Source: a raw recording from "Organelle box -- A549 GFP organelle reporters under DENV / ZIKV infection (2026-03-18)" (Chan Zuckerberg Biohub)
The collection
Live A549 human lung adenocarcinoma cells, each well carrying one GFP-tagged organelle marker, were imaged in 3D under four conditions: two uninfected replicate wells, Dengue virus and Zika virus. With this marker there are 18 uninfected, 9 Dengue and 9 Zika fields; fields of one well may overlap and are not independent replicates.

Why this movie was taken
It is one uninfected control field, well A1, not chosen for what it shows. Left: GFP-tagged MAP4, a marker for microtubules, as a maximum projection that may not span the cells' whole depth. Right: the same field in label-free phase, one plane, reconstructed from brightfield. Spinning-disk confocal, 0.353 µm per pixel. There are only 4 frames, at 0, 6, 12 and 18 h after the first, so cells can move, divide or detach unseen between them. Fluorescence is shown with gamma 0.7 and fixed contrast; the brightest parts can saturate. No correction for bleaching, drift or focus was added. Machine-predicted nucleus and membrane channels exist in the archive but are not shown.

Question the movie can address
Without virus, what do the cells' number, shape and arrangement and the MAP4 signal look like at each time point, and do they change over 18 h?

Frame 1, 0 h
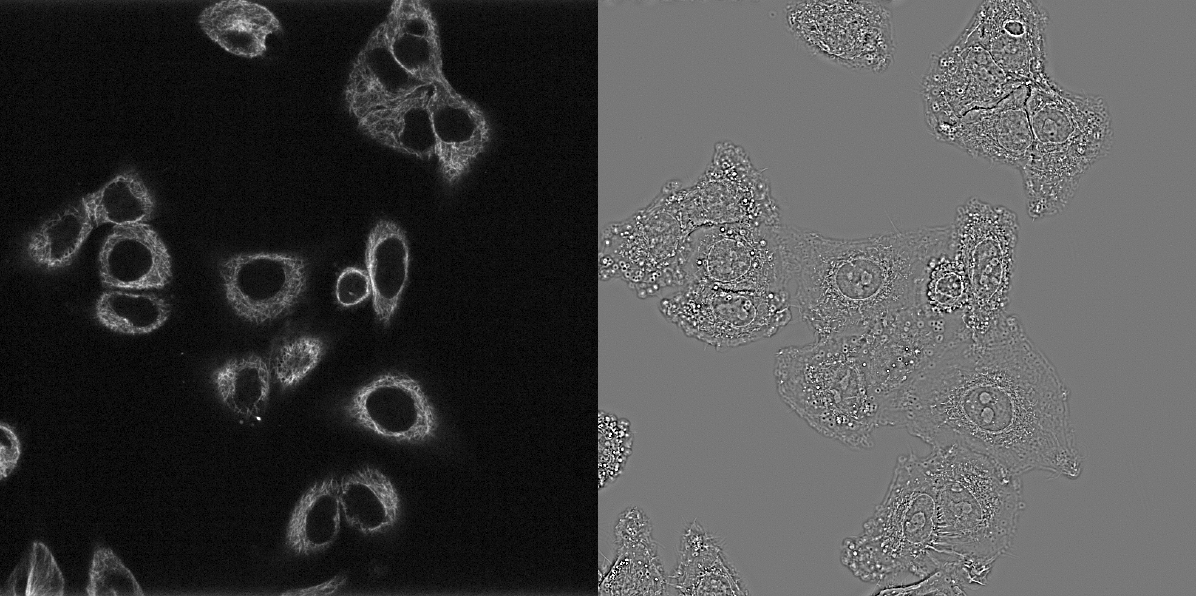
These are A549 cells, an epithelial line from a lung adenocarcinoma, growing as a subconfluent layer that covers a little over 40% of the substrate. MAP4 binds along the microtubule lattice and stabilises it, so its GFP tag reports the interphase network that positions organelles, carries vesicles and, at division, is rebuilt into a spindle. Flaviviruses remodel the cytoplasm around the nucleus, so this uninfected field shows how much number, shape and MAP4 pattern vary without virus. At 6 h spacing, most of a mitosis, typically about an hour, would fall between frames.

About 20 cells are in view, some cut by the edges, and all whose MAP4 can be read look interphase: fine filaments weave a basket around a dark nucleus, which excludes MAP4, and no spindle is visible. Phase shows nucleoli in several nuclei, supporting this. The spread cells reach well beyond their MAP4 baskets, so cells that look separate in MAP4 already touch: in phase about 13 of them form one continuous central sheet, beside a four-cell upper-right island and some edge cells. Their thin margins probably hold microtubules that lie outside the projected depth or are too faint here. Granules or vesicles crowd many cells' cytoplasm. One small round cell beside an elongated neighbour has only a thin MAP4 shell around a dark interior; it may be poorly attached, recently divided or unhealthy, and one frame cannot tell.

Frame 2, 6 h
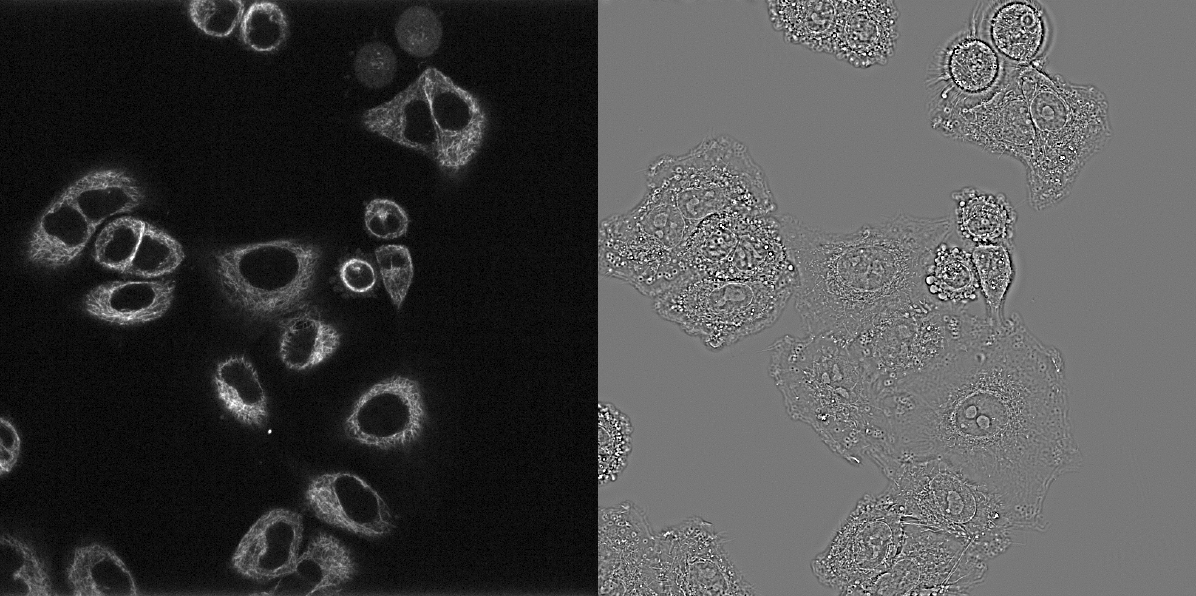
The population is proliferating: three sites that held one cell at 0 h now hold two smaller cells each, probably daughters of divisions completed unseen, although the top-edge site is cut off and its second cell may have moved in. In the left-hand island, two interphase baskets meet along a bright MAP4 line, probably microtubules packed against the new contact. The elongated cell beside the small round one has been replaced by a rounded and a tapered cell, each with MAP4 gathered beside its nucleus, as expected of a centrosomal array in young sisters.

The two upper cells of the upper-right island have rounded together into smooth spheres on thin retraction fibres, and their interphase network is gone. MAP4 is now dim and diffuse, about a third of a neighbour's basket, with no dark nucleus and a small central cluster of brighter, short elements, probably the lower part of a spindle. Mitosis is therefore the best reading: mitotic phosphorylation lowers MAP4's affinity for microtubules (shown for Xenopus MAP4, PMC7479186), and rounded cells in another uninfected well combine the same dim MAP4 with a clear spindle. Detachment or death fits less well.

The large spread cells keep their baskets. The small round cell remains round and blebbed around a bright MAP4 shell, making recent division less likely than poor attachment or ill health.

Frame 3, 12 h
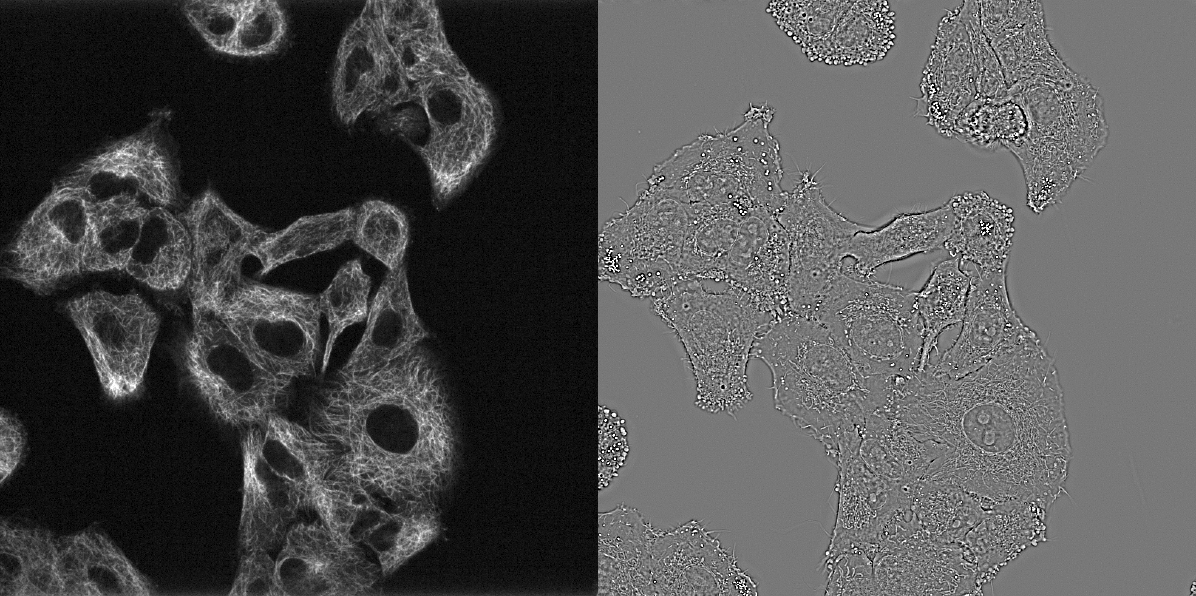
The sheet is growing: about 30 cells are now in view against about 21 at 0 h, and cells cover roughly 52% of the substrate, up from 42%. Phase shows that the central cells were already joined at 0 h, so this is expansion of an existing sheet, and gaps have opened among its smaller cells. Where the rounded, tapered and blebbed cells stood at 6 h are domed, tailed and triangular cells with interphase MAP4 filaments, and an elongated cell now bridges toward the left. The blebbed cell is no longer recognisable; if it spread, poor attachment fits better than ill health, but it may have moved or been lost. The broad central cell is not at its old site; its nucleus had enlarged by 6 h, and two broad, smooth cells now lie just below, so it may have divided or shifted.

In the upper-right island, at least three spread interphase cells fill the site of the two rounded ones, which fits re-spreading after division and argues against death. A different, smaller cell is now rounded: it sits where the lower-left cell of this island had an interphase basket at 6 h, and its MAP4 is dim with no clear nucleus. It is probably that cell entering or finishing mitosis, though no spindle is clear.

MAP4 now reaches most margins, even in the large spread cell whose phase outline barely changed. That supports microtubules lying outside the earlier projected depth, probably nearer the substrate, as the main cause, rather than a network-wide assembly.

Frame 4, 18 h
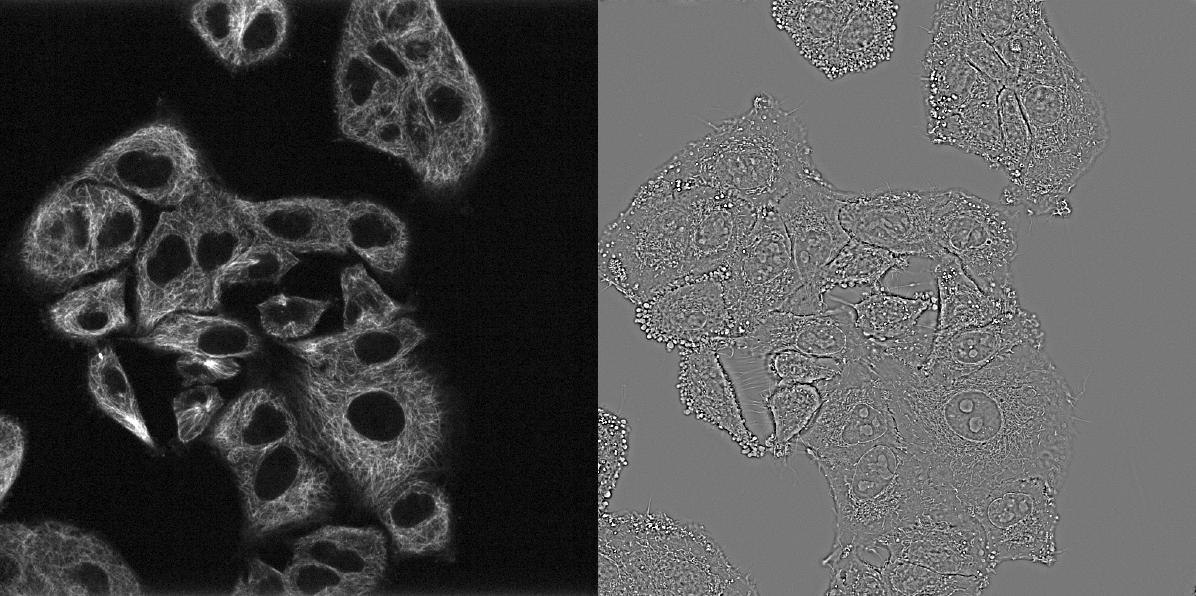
The population is still dividing: about 35 cells are now in view, against about 21 at 0 h. Two small cells lie side by side below the central elongated cell, where larger cells lay at 12 h. Each gathers its MAP4 filaments into thick bundles that fan from a bright focus, rather than an even basket. They are probably daughters rebuilding interphase arrays after an unseen division. Two more small cells beside the central gap may be another pair, but their parent cannot be traced, and no spindle is visible.

The trapezoid cell at the left edge of the sheet has been replaced by two smaller ones, a compact cell over its former nucleus and a narrow tapered cell below, possibly daughters. Fine fibres, probably retraction fibres, span the space between the tapered cell and the small pair.

The upper-right island has no rounded cell left and now holds about seven cells where four stood at 0 h, with two small ones at the site of the 12 h rounded cell. That favours division over simple re-spreading, although the island runs out of view and cells may have moved in. Its lower tip now touches the central sheet.

The bridging and domed cells now show clear nuclei, while MAP4 is dark between some neighbours that phase shows as continuous, so the projected depth has probably shifted slightly upward again. The large spread cell keeps its wide MAP4 network and paired nucleoli, and its nucleus has enlarged from about 200 to 250 µm² since 0 h.

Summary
A549 cells proliferate as an adherent epithelial layer, and each cell alternates between a spread interphase form, with a microtubule network around its nucleus, and a brief rounded mitosis. At 0 h about 20 cells are in view, most already joined in one central sheet, with MAP4 filaments woven around dark nuclei. By 6 h three sites hold two smaller cells in place of one, probably after unseen divisions. Two cells in the upper-right island have rounded, with dim, diffuse MAP4 and a small central cluster of brighter elements, so they are probably in mitosis. By 12 h spread cells fill their site and a third cell of that island has rounded; by 18 h the island holds about seven cells where four stood. About 35 cells are then present. Two small neighbours, probably recent daughters, carry thick MAP4 bundles, and fine fibres mark withdrawn margins. No complete spindle is seen, so divisions are inferred from rounding, small pairs and counts, and migration across the edges may also change the count.

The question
The movie answers this partly. Without virus, cells number about 21, 24, 30 and 35 at 0, 6, 12 and 18 h, and their cover rises from about 42% to 57% of the field. The arrangement changes less than MAP4 suggests: phase shows the central cells already joined at 0 h, and this sheet expands, opens small gaps and by 18 h touches the upper-right island. Individual cells round, spread, taper or elongate, while the largest spread cell barely changes shape. MAP4 remains a filamentous interphase network in most cells; the exceptions are the dim rounded cells (6 and 12 h), the small blebbed cell's shell (0 and 6 h) and the bundled small cells (18 h). MAP4 fills about 38% of the cell-covered area at 0 and 6 h but 73% and 64% at 12 and 18 h. The jump probably reflects projected depth, though smaller rises in other uninfected fields leave room for real change, so MAP4 extent and brightness cannot be compared reliably over time. One field cannot represent uninfected wells or show any viral effect.

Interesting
1. Two neighbouring cells are rounded together at 6 h, with dim, diffuse MAP4 and a central cluster. They could be sisters entering mitosis nearly in step, or cells detaching temporarily. Mitosis is likely, because the island later holds more cells and rounded cells in another uninfected well show the same dim MAP4 around a clear spindle; that they are sisters is a guess. Full-depth imaging every 5 minutes with a DNA dye would show chromosomes, spindle and lineage.

2. The large spread cell keeps one big nucleus with prominent nucleoli and does not visibly divide over 18 h, while smaller neighbours probably do. Its nucleus enlarges from about 200 to 250 µm², which could mean growth through a long interphase or flattening; it may also be polyploid or senescent. Its persistence is fairly certain, its cause is not. DNA content, EdU uptake and senescence markers, after longer tracking, would separate these.

3. The small pair at 18 h gathers MAP4 into bundles fanning from a bright focus. These could be centrosomal arrays regrowing after division, or microtubules compacted in poorly spread cells. Confidence is low to moderate. Co-labelling tubulin and pericentrin, then following spreading, would test this, and tubulin in untagged cells would show whether tagged MAP4 promotes bundling.

